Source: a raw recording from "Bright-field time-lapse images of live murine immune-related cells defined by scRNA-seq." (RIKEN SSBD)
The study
Single live mouse cells were filmed in bright field, then isolated by an automated cell picker and profiled by single-cell RNA sequencing, which gave each cell its type. One set covers three cell lines (T cell, leukemia, hematopoietic progenitor), apparently imaged as a mixture (inferred from the file name); another covers primary blood CD4+ T, CD8+ T and B cells.

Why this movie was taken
It is one of many recordings collected to pair a cell's label-free appearance with its sequencing-defined type. This cell was assigned to the hematopoietic progenitor line. Nikon Ti2-E inverted microscope, 20x objective, one focal plane, 30 frames 1 min apart (0 to 29 min). Grey levels are optical contrast and depend on focus; there is no fluorescent marker. The field is a 32 x 32 µm crop, enlarged 4x from 100 x 100 pixels (0.08 µm per pixel as shown), with fixed contrast and no averaging. The crop appears re-centred on the cell in each frame, so travel across the dish cannot be read. No treatment, stimulus or control is recorded; medium, temperature and substrate are unknown.

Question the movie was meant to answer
What do the outline, surface and internal texture of this cell look like over 29 min, and do they change?

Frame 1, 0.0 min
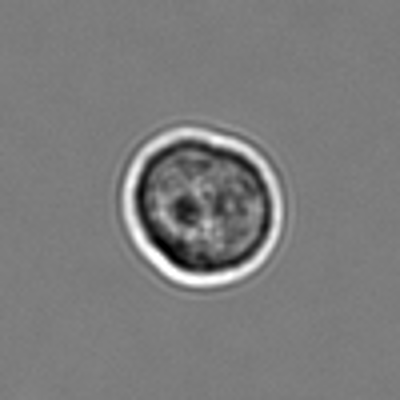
This is a single mouse hematopoietic progenitor-line cell, an immature blood cell that grows in suspension. In such lines a large nucleus with prominent nucleoli typically fills much of the cell, leaving a fairly thin cytoplasm packed with ribosomes, mitochondria and vesicles. A contractile actin-myosin cortex under the membrane sets the shape: its tension, balanced against internal pressure, rounds the cell, while local weakening or actin assembly lets the surface bulge or ruffle. The recording asks how much of this activity an undisturbed, unlabelled cell shows over 29 minutes, so that its appearance can be paired with its transcriptome.

At the start the cell is rounded and about 11–12 µm across, with a continuous, sharply refracting edge that suggests an intact membrane. It has no spread lamella or long protrusion, so it is probably only weakly attached, if at all. Its cortex is not uniformly taut: one flank is flattened, and a shallow notch on the opposite side separates two gently curved stretches of surface. The interior is heterogeneous, with a compact dense body about 2 µm wide and a patchier one beside it. These could be nucleoli, but vacuoles or organelle clusters would look similar without a stain, and the nuclear boundary cannot be traced. The cell shows no cleavage furrow, extensive blebbing or shrinkage, so nothing here indicates division or death.

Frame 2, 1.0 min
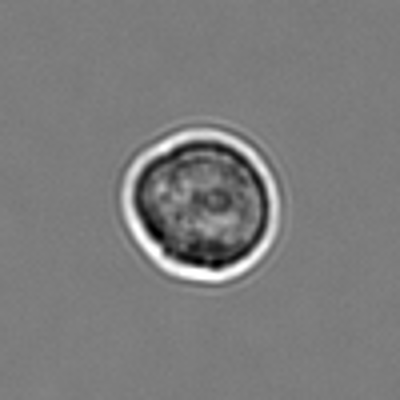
The cell reshapes its surface and reorganises its visible interior within one minute, while its size barely changes. The notch seen at the start is gone and a similar one now lies roughly 40° further around the margin, yet the previously flattened flank has stayed where it was and merely gained a small indentation and a blunt corner. A cell turning in the image plane would have carried both dents together, so its actin-myosin cortex probably relaxed in one place and contracted in another. Cortical actin in other cells turns over in tens of seconds, fast enough for this.

The interior suggests that some tipping out of the image plane took place as well: the compact dense body is no longer visible, and a ring-like body about 2 µm across now lies near the centre. A nucleolus is unlikely to dissolve this quickly, so it more probably left the focal plane, though a focus shift could also hide it. The ring could be a nucleolus or a vacuole. The margin remains continuous and shows no blebs, so the cell appears intact.

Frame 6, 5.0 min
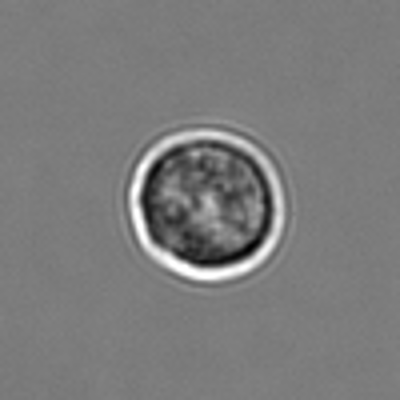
The cell keeps remodelling its surface and ends nearly round, with one shallow dent left, while its overall size stays about the same. The notch seen at 1 min has gone by 2 min, when a blunt corner forms on another flank. At 3 min a low, faint-edged bulge with a notch beside it occupies that flank; by 4 min it has been absorbed into a smooth oval, which then rounds up.

Such brief deformation probably reflects local weakening or actin assembly in the cortex, followed by myosin-driven retraction. The bulge is too shallow to call a classic bleb. The ring-like body is still recognisable near the centre at 2 min although the outline has changed, so rolling alone does not explain the dents. Later the interior shows two dense bodies at 4 min and a mottled pattern at 5 min, consistent with tilting, organelle movement or focus drift. The intact margin and reversible shape changes suggest a living, mechanically active cell.

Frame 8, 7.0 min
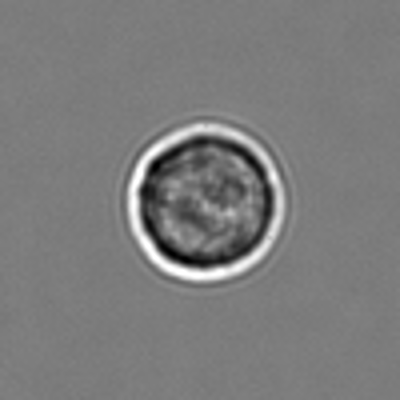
The cell holds its near-spherical form while the flatter part of its cortex changes place. The single dent left at 5 min does not fill in at first: by 6 min it has broadened into a flattened stretch on almost the same flank. By 7 min that flank has rounded out, and another flattened stretch, bounded by blunt corners, lies roughly a quarter-turn around the margin. Local actomyosin tension probably eased on one side as the cortex was drawn in on the other, although a roll of this weakly held cell could also carry the flattening round.

The interior cannot settle this. A small dark spot in a paler centre at 6 min gives way to two diffuse dense patches at 7 min, and neither can be followed between frames. The patches recall the pair at 4 min, so the same nucleoli or organelle clusters may be tilting in and out of focus, but their identity is unproven. Size is nearly unchanged and no bleb or protrusion forms, which fits small cortical adjustments at roughly constant volume.

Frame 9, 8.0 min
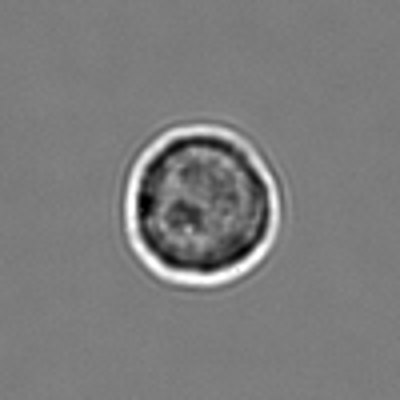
The cell shifts its flattened flank again, and this time its interior argues for local cortical remodelling rather than a simple roll. The stretch that was flat at 7 min has become more rounded, while a new straight stretch ending in a blunt shoulder has formed roughly a quarter-turn around the margin. A dense patch inside the cell stays in nearly the same place, and a dark spot under the membrane on the side away from the new flattening moves only about 1 µm, in the opposite direction to the flattening. Turning in the image plane would have carried them all together. Actomyosin tension therefore probably rose, or support for the membrane fell, at the new site as the old one relaxed.

The persistent patch looks more compact and darker, with a small bright granule beside it, whereas its former partner has faded; slight tilting, organelle movement or defocus could explain this. The patch could be a nucleolus or an organelle cluster. Overall size is essentially unchanged.

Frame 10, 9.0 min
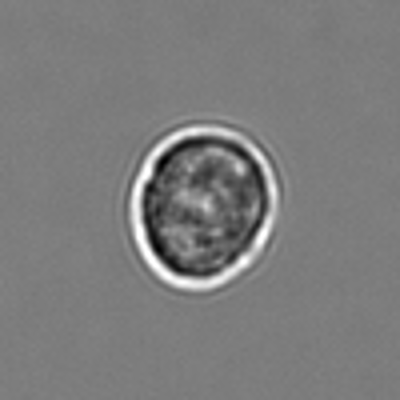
The cell's cortex is drawn in on two nearly opposite flanks, and the cell becomes slightly oval, while its overall size stays about the same. The straight stretch seen at 8 min has rounded out. A small, sharp notch has formed on one side, and a shallow, slightly concave stretch with a blunt edge on the other. Uneven actomyosin tension probably pulls these sites inward while the rest of the surface bulges to hold volume. The dents are shallow and leave no waist, so they do not look like a cleavage furrow.

The compact dense patch has given way to scattered dark patches around a paler centre, and the dark spot under the membrane is no longer distinct. A nucleolus would hardly disperse in a minute, so tilting, organelle movement or a focus shift is more likely. The 8 min note ruled out turning in the image plane, but not tipping out of it. Tipping could contribute here, so local contraction is favoured rather than shown.

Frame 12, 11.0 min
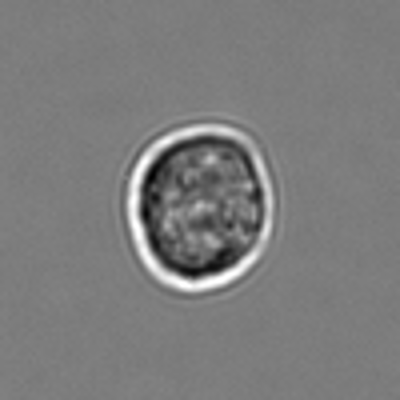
The cell pushes out a low, broad bulge and takes it back within about two minutes, much like the one at 3 min. By 10 min a stretch of margin about 5 µm long bows out by less than 1 µm between an abrupt corner and a small notch, with a fainter edge than the rest of the cell. By 11 min this flank is smooth and somewhat flattened, and the cell is oval with a blunt point at one end.

Probably the cortex weakened or let go of the membrane there, internal pressure pushed it out, and reassembled actomyosin pulled it in. In other cells, small blebs retract in about this time, but a brief ruffle or thin fold could look similar. While the bulge forms, the paler centre stays nearly in place, supporting local remodelling over rolling of the whole cell.

By 11 min the interior is rearranged, with a dark patch under the membrane beside the blunt end, so tilting or defocus may contribute to this later change. Overall size is similar.

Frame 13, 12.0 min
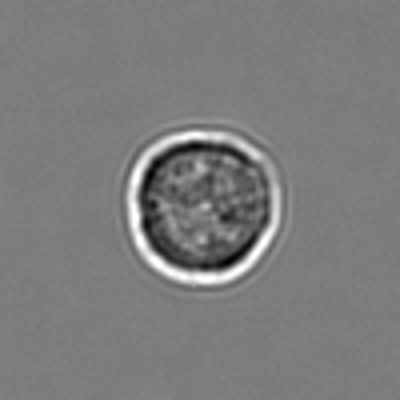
The cell rounds up from its oval shape and again pushes out a low bulge, apparently on the flank where the 10 min bulge had been taken back. Its long axis shortens from roughly 13.5 to 12.5 µm as its short axis widens, so its outline area barely changes. The blunt point has gone, consistent with cortical tension drawing that end in and cytoplasm shifting sideways.

The new bulge spans 5–6 µm between two corners, and its edge is fainter than the rest. A dark spot under the membrane on the opposite side moves less than 1 µm, and a bright central spot stays nearly in place, favouring local deformation over rolling. The cortex there probably remained weak after the first retraction, letting internal pressure push it out again. A fairly even grey patch beneath the bulge could be organelle-poor cytosol, as in blebs, but a ruffle or thin fold remains possible. Other internal patches changed, so tilt or defocus may contribute.

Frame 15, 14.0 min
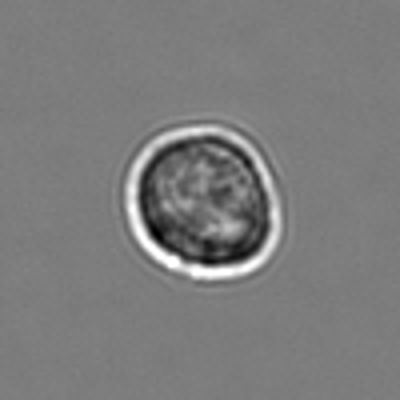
The cell takes back its second low bulge within about a minute, then draws that side in further while the adjoining surface rounds out. By 13 min the corners bounding the bulge have softened and the cell is nearly round, with a pale streak running inward from that flank between two dark patches under the membrane. The streak could be a membrane or cortical fold left by retraction, though organelles or an out-of-focus ridge could look similar.

By 14 min the upper part of the former bulge belongs to a nearly straight stretch about 6–7 µm long. The neighbouring flank, straight at 12 min, is now broadly rounded, and a small notch has appeared further around. Rebuilt actomyosin cortex probably pulled the bulge in and pushed cytoplasm sideways at roughly constant volume, since overall size is similar.

A bright central area persists at 13 min, favouring local retraction first. The interior then rearranges by 14 min, so tilting may contribute to the later change.

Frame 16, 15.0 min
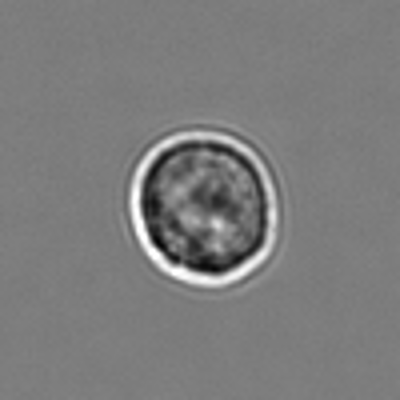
The cell rounds out the flank it had drawn in and flattens the neighbouring one, again changing shape with little change in overall size. The long straight stretch at 14 min now curves outward, while the adjacent flank, broadly rounded a minute ago, has become a straight facet about 4–5 µm long between two blunt corners. Actomyosin tension probably eased at the first site and rose at the second, with cytoplasm shifting between them.

The small notch seen at 14 min stays at nearly the same place but becomes shallower, as though a minor cortical fold is smoothing out. Its fixed position argues against the cell having turned in the image plane and carried the straight stretch round.

The dark central patches look more compact, and a bright area near the new facet seems to have moved about 1 µm inward. Cytoplasm pushed in with the cortex could do this, but tilt or defocus could too, and neither feature can be identified without a stain.

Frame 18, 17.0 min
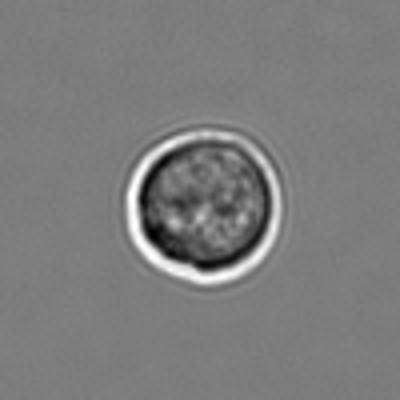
The cell fills out its flattened facet and becomes nearly round, while a flank roughly a quarter-turn away briefly pushes out another low bulge. The facet seen at 15 min is already curved by 16 min, so tension there probably eased within a minute. At 16 min a faint-edged swelling about 3 µm long and less than 1 µm high lifts from that neighbouring flank, and a dark spot and a rounded body lie just beneath it. By 17 min it has merged into a smooth curve. Like the earlier bulges, it fits brief cortical weakening followed by repair, although a ruffle is possible.

The notch disappears at 16 min, and a similar one lies about 1 µm further round at 17 min. It could be a new fold beside the retracted bulge or the old one shifted by slight rolling.

The subsurface bodies give way to a dark band, and two central patches appear; tilt, organelle movement or defocus could explain this. Overall size remains similar.

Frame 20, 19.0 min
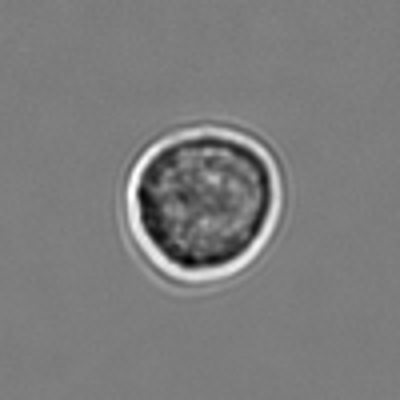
The cell draws in one flank and releases it within about a minute, then tightens the opposite side, where a thin pale crescent now stands off the cell body. At 18 min a straight facet about 5 µm long, ending in a blunt corner, forms on a flank that was only slightly flattened at 17 min, and a very faint extra rim appears along part of the far side. By 19 min the facet has rounded out, a straighter stretch about 4 µm long lies nearly opposite, and the crescent over it runs for roughly 8 µm with its rim about 1.5 µm outside the bright body edge.

Actomyosin tension probably rose and fell at the first site before dominating at the second. There the membrane may have come away from the drawn-in cortex as a shallow, broad bleb; a thin actin sheet could look the same. The rim exceeds the cell's ordinary optical fringe only slightly at 18 min, but clearly on this one flank at 19 min.

The notch shifts about 1.5 µm round the margin by 18 min and then nearly stops. Slight rolling probably contributes, but would not by itself erase the facet. The two central patches give way to a diffuse one, then to a finely mottled interior; tilt, organelle movement or defocus remain possible.

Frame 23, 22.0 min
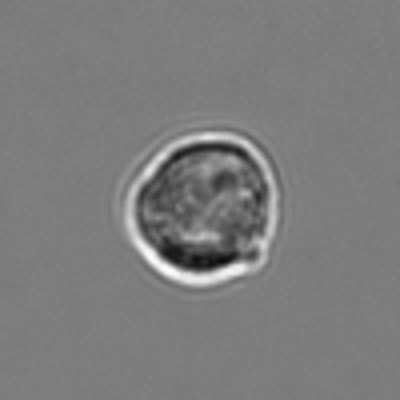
The cell moves its pale crescent from one flank to another while its body rounds up, then deforms more sharply, pushing out a small, abrupt projection. At 20 min two flanks are drawn into straight facets about 4 and 5–6 µm long, and a low crescent lies beside one of them. By 21 min both facets have largely rounded out, so the raised actomyosin tension there probably fell within a minute. A longer crescent, about 10 µm along the margin with its rim up to about 1.7 µm outside the body edge, now stands roughly a quarter-turn away. It resembles membrane lifted off weak cortex as a broad, shallow bleb, although a thin actin sheet is possible.

By 22 min that crescent is gone. A faint-edged projection about 2 µm wide and less than 1 µm high sits at a corner of the cell, near one end of where it had been. A flank roughly opposite is slightly concave and carries a faint crescent of its own. In crawling Dictyostelium, blebs form preferentially at concave stretches, where membrane tension pulls outward (PMC5532237); that could apply here. The projection may be a small bleb, but a tight fold or ruffle is equally possible.

The dark band under the membrane stays on nearly the same flank from 21 to 22 min, favouring local deformation over in-plane rolling. A dark patch about 2 µm wide appears inside, perhaps a nucleolus or organelle cluster tilted into focus.

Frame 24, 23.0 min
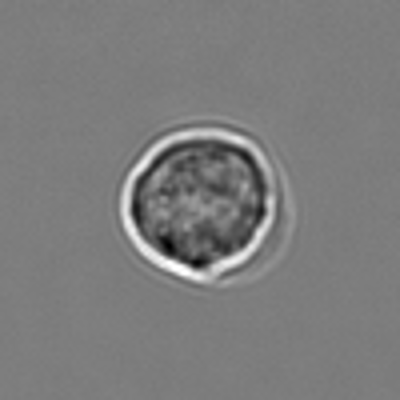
The cell pushes out its tallest protrusion so far, a pale crescent about 10–12 µm long and up to about 2 µm high, where the small 22 min projection stood. It is similar in length to the 21 min crescent and overlaps the same flank, so this part of the cortex has probably given way again. The sharp margin of the cell body persists beneath it, straighter and drawn inward. The crescent is nearly featureless with a faint outer edge, so it is thin or organelle-poor. It stands well beyond the halo seen around the rest of the cell, which makes an optical fringe unlikely.

The membrane probably came away from a weak cortex and filled with cytosol, as in a broad bleb, with the 22 min projection perhaps its beginning. An actin-driven sheet could also form this fast. The opposite flank remains slightly indented, consistent with contraction raising pressure, and its faint 22 min crescent is no longer visible.

The dark band beneath the membrane gives way to two spots, and the central patch is lost, so tilt, organelle movement or defocus may contribute. The cell body shows no gross swelling or collapse, so membrane rupture is not evident.

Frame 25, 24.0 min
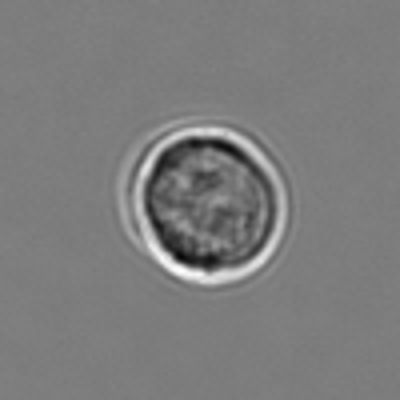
The cell loses the pale crescent seen at 23 min and, within the same minute, shows another on nearly the opposite flank, where lower crescents stood at 20 and 22 min. Two weak stretches of cortex therefore seem to be giving way in turn. The first flank's straight, drawn-in margin has filled out into a smooth curve, probably because rebuilt actomyosin cortex pulled the membrane back. The new crescent is about 10 µm long and 1–1.5 µm high, with a sharp body margin persisting beneath it.

The two dark spots under the membrane keep nearly the same positions relative to the cell body, although they now merge into a band. This argues against in-plane rolling carrying one crescent round. Cytosol displaced by the first retraction may have helped lift membrane from the other weak site. A thin actin sheet fits as well. A protrusion travelling steadily round the margin, like the circling blebs known in other cells, fits less well with this back-and-forth order, but one-minute sampling cannot exclude it. Tipping out of the image plane could also bring a standing bleb into profile or hide it.

A faint arc now lies just inside the recovered flank; it could be residual cortex, a nuclear boundary or a focus fringe. The body's size is essentially unchanged.

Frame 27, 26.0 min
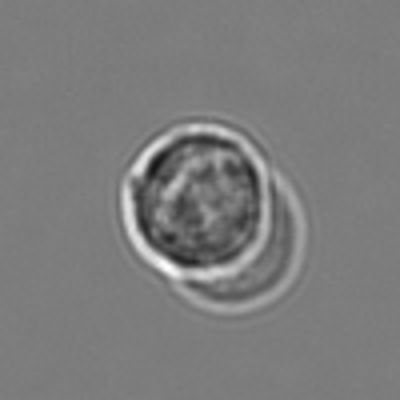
The cell partly withdraws one protrusion, then pushes out its largest on the opposite side. By 25 min the 24 min crescent is fainter and lower, and the cell body is smooth and slightly egg-shaped. By 26 min it is gone and a notch indents that flank. A smooth dome, about 11–12 µm across its base and 3.5–4 µm high, covers the flank that recovered after 23 min, suggesting that its cortex remained weak.

The dome's rounded outline and pale, finely granular interior favour a bleb over a thin actin sheet. Contraction near the notch probably pressurised the cytosol, lifting membrane away from the cortex. The sharp inner margin may be cortex left behind, or the edge of the denser cell body.

The dome adds roughly a third to the outline area, yet the body scarcely narrows. The bleb may be shallow in depth, the body may have lost height, or water may have entered. Earlier protrusions were reversible, but early membrane injury cannot be excluded from this frame alone.

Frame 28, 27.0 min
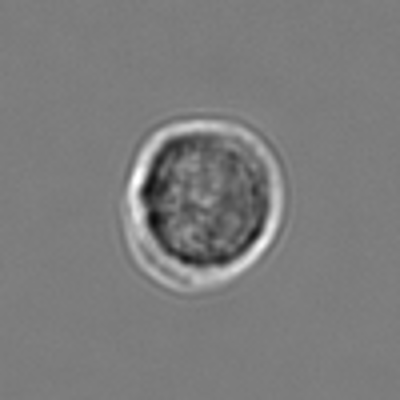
The cell's largest protrusion is almost wholly gone within a minute, and a much smaller one now stands on the neighbouring flank. The dome of 26 min has given way to a smooth, continuous margin, while a pale crescent about 7–8 µm long and 1–1.5 µm high lies roughly a quarter-turn away. This fits a bleb whose cortex was rebuilt and contracted, returning cytosol to the body, which looks slightly broader. In other cells, expansion stops after 10–30 s and retraction takes 1–2 min (PMC4632591), so losing a dome this tall in at most a minute is quick but plausible. The smooth, uncollapsed body also makes the membrane injury left open at 26 min less likely.

An indentation flanked by two dark spots lies near the earlier notch. If it is the same fold, it shifted roughly 30° in the direction opposite to the protrusion, so simple in-plane rolling does not explain both changes. Returning cytosol may have lifted membrane at another weak site, or the bleb may have travelled round the margin while shrinking; one-minute sampling cannot separate these. The internal pattern cannot be matched with that at 26 min, so the cell may also have tipped and hidden part of the dome above or below its body.

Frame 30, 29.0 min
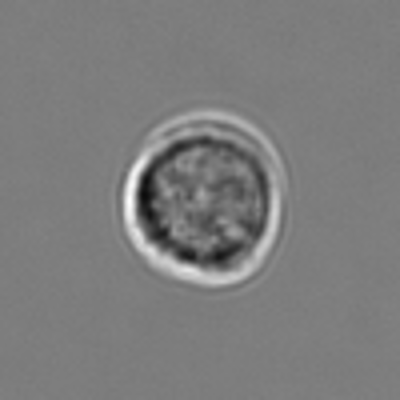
The cell takes back its side protrusion and then pushes out another on nearly the opposite flank, so its cortex is still active when the recording ends. By 28 min the 27 min crescent has shrunk to a faint sliver over a straight facet about 4 µm long, and the rest of the cell is nearly round. Actomyosin probably rebuilt there and pulled the membrane in. By 29 min that facet has mostly filled out, leaving a slightly rippled margin, while a pale crescent about 11 µm across and 1.5 µm high covers the other side above a sharp body margin.

This repeats the switching between flanks seen from 20 to 26 min, but at a new place on the margin. The near-round state at 28 min weakens the idea of one bleb simply travelling round. Internal pressure more probably lifted membrane at a new weak site, although a thin actin sheet, or a bleb tipped into view, remains possible.

Crescents began faintly at 18–19 min and have mostly been more conspicuous since 21 min, but why is unknown; phototoxic or culture stress cannot be excluded. The body neither collapses nor divides, so the cell appears alive. The dark spot seen inside at 28 min is lost, perhaps by tilt or defocus.

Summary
This cell's shape reflects a balance between internal pressure and a membrane-supporting cortex, probably tensioned by actomyosin. Where the cortex tightens, the surface flattens or dents; where it weakens, or actin assembles, membrane can move outward.

From 0 to 17 min the cell stayed rounded, about 11–13 µm across, while facets and notches came and went within one to a few minutes. Low bulges, mostly less than 1 µm high, appeared at 3, 10, 12 and 16 min and were taken back within about a minute. Inner landmarks sometimes stayed put, as at 8 and 10 min, so rolling alone does not explain these changes.

A second kind of protrusion then built up: thin, pale crescents standing off a sharp body margin. They were barely detectable at 18 min, clear at 19 min and about 10 µm long by 21 min. From 20 to 26 min they switched between two broad, roughly opposite parts of the margin, growing to about 2 µm high at 23 min and to a dome 3.5–4 µm high at 26 min. The dome was almost gone at 27 min, and smaller crescents followed at 27 and 29 min. Rapid, repeated recovery fits blebbing in a living cell, and blebs in other cells retract over 1–2 min (PMC4632591). Thin actin sheets remain possible for the crescents, and tipping could hide or reveal a standing bleb.

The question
The movie answers the question partly. The outline and surface are clear: a rounded cell with a continuous, sharply refracting margin changes shape almost every minute. Facets and notches dominate early (0, 8 and 15 min), and reversible crescents join them from 19 min (21, 23, 24, 26, 27 and 29 min). Body size changes little, and no division or collapse occurs.

Internal texture is answered poorly. Dense patches, a ring-like body and mottling come and go, and from 20 min the pattern in one frame can hardly be matched to the next. One focal plane without a stain cannot separate organelle movement from tilt or defocus. The bright halo also weakens by about a tenth over the recording, so focus or the cell's refractive contrast changed.

One cell cannot show whether this appearance distinguishes the progenitor line. In three other recordings of this line, two cells mainly dented and ruffled, and one repeatedly erupted in many small blebs and rounded up again; none showed clear broad crescents like these. Surface activity therefore varies widely within the line.

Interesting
1. The crescents emerged gradually from 18–19 min, after a long stretch with only dents and low bulges. Cortical weakening, rising contractility or light and culture stress could explain this, or it may be a chance burst: another cell of the line blebbed in bursts every 6–7 min or so from the start. The change is clear; its cause is unknown. Longer recordings at several light doses, with a viability dye, would test stress.

2. Protrusions alternated between flanks at 20, 21, 22, 23, 24 and 26 min, and moved to nearly the opposite side again by 29 min. Cytosol returning from one bleb may load a weak cortex elsewhere. The order fits alternation better than steady circling, but I have low to moderate confidence, because one-minute sampling and out-of-plane tipping could mimic it. Imaging membrane and F-actin every few seconds, with and without a myosin inhibitor, would separate these and test for actin sheets.

3. The 26 min dome added about a third to the outline area, yet the body scarcely narrowed. The body may have lost height, the dome may be shallow, or water may have entered. The area change is fairly secure, but any volume change is not. Fast three-dimensional imaging with a volume-exclusion dye would measure it.

